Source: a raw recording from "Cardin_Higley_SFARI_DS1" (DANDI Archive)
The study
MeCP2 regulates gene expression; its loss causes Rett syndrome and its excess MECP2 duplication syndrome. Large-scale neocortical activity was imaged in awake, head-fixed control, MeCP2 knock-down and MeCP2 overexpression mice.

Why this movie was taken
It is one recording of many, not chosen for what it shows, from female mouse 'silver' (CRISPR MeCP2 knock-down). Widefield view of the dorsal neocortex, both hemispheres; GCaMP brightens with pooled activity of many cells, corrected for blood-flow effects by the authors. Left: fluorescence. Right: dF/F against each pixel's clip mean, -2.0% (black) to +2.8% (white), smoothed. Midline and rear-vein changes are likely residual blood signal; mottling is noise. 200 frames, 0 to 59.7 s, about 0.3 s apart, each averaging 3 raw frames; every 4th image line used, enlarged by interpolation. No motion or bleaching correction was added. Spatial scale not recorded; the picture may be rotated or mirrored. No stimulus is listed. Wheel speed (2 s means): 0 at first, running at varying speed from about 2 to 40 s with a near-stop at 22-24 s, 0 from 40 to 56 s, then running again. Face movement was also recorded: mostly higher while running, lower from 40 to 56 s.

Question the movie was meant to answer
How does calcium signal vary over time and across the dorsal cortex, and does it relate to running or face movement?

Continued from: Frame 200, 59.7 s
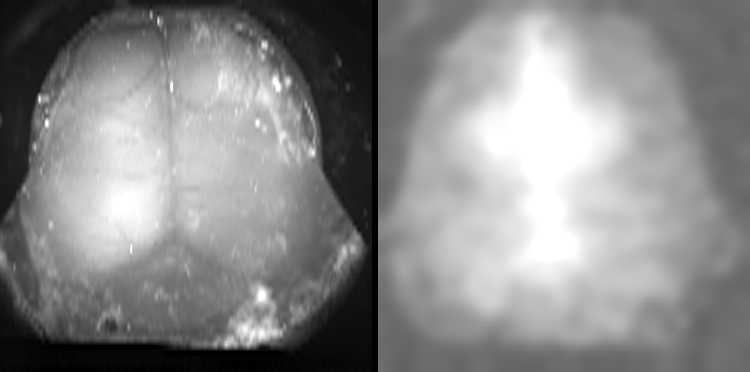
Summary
Cortical neurons let in calcium when they fire, and GCaMP pools this across each area. Thalamic, callosal and arousal inputs normally make the two hemispheres vary together, and matching front-central areas do so almost perfectly here (correlation 0.99). Both hemispheres start low while the mouse is still (0 s), reach average by 3.3 s as running begins, and peak near 4.8 s. The signal is close to average by 6.6 s, as speed halves. Smaller bilateral rises follow (7.8, 14.1, 19.2, 25.5 to 28.5, 37.5 s), separated by lows at 12.3, 16.5, 30.6 and 32.4 s, mostly in slower parts of the run. From 39.6 s, as running stops, the cortex settles lower, deepest near 45.9, 54.3 and 55.5 s, with paired front-central, probably motor and somatosensory, areas lowest away from the vessels. It recovers around renewed running after 56 s, and those same areas reach their highest level, about 2.6%, by 59.7 s. Changing neuromodulatory and thalamic drive probably explains much of this. Midline and rear-vein swings often diverge from cortex and probably reflect blood content; the veins brighten and darken without shifting sideways.

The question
The movie answers this partly. Calcium signal varies over about a second to many seconds, mostly on both sides together, with the clearest regional change in front-central cortex. It relates to running: front-central cortex averages about 1.2% below the clip mean at rest and 0.6% above it while running. Within the long run it also follows speed (correlation about 0.8 across 18 averages of 2 s), although cycles such as the one at 36.0 to 37.5 s fit loosely. Face movement falls and rises with running, but neither within the run nor at rest does higher face movement go with higher signal, so it explains little beyond running. The front midline follows speed at least as closely (0.87), and tissue behind the neocortex does so too (0.64), so blood signal could account for part of the relation; in other mice even calcium-insensitive GFP brightens at running onset (PMC12119086). In another clip of this mouse the cortex again rises with running but follows speed only weakly (0.24), and a control mouse also rises at running onset, so coupling to running is not peculiar to this animal. One or two mice say nothing about MeCP2's effect.

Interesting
1. Paired front-central areas are low at rest (0, 45.9, 54.3 s) and highest at 59.4 to 59.7 s. They may be especially sensitive to arousal or movement. I am moderately confident in the pattern, less in the cause, because they were also low at 32.7 s during running. Atlas registration, pupil recording and local silencing of cholinergic input would test it.

2. Cortical signal rises with running speed in this run, whereas in other mice activation fell with increasing speed (PMC10120783). The drive may scale with effort here, or blood signal may carry the relation. My confidence in a neuronal cause is low to moderate. Full-rate wheel and face traces, with electrode recordings or a calcium-insensitive channel, would separate these.

3. The rear junction swings independently of cortex (bright at 30.3 s while cortex is low, and very dark at 56.7 s when front-central cortex is already rising), by up to 3.5% in 0.3 s. Venous filling, an up-and-down brain displacement or imperfect blood correction could cause this; sideways brain movement could not, since the veins stay in place. I am fairly confident it is largely non-neuronal. Calcium-insensitive fluorescence, focus tracking and breathing measurements would test it.

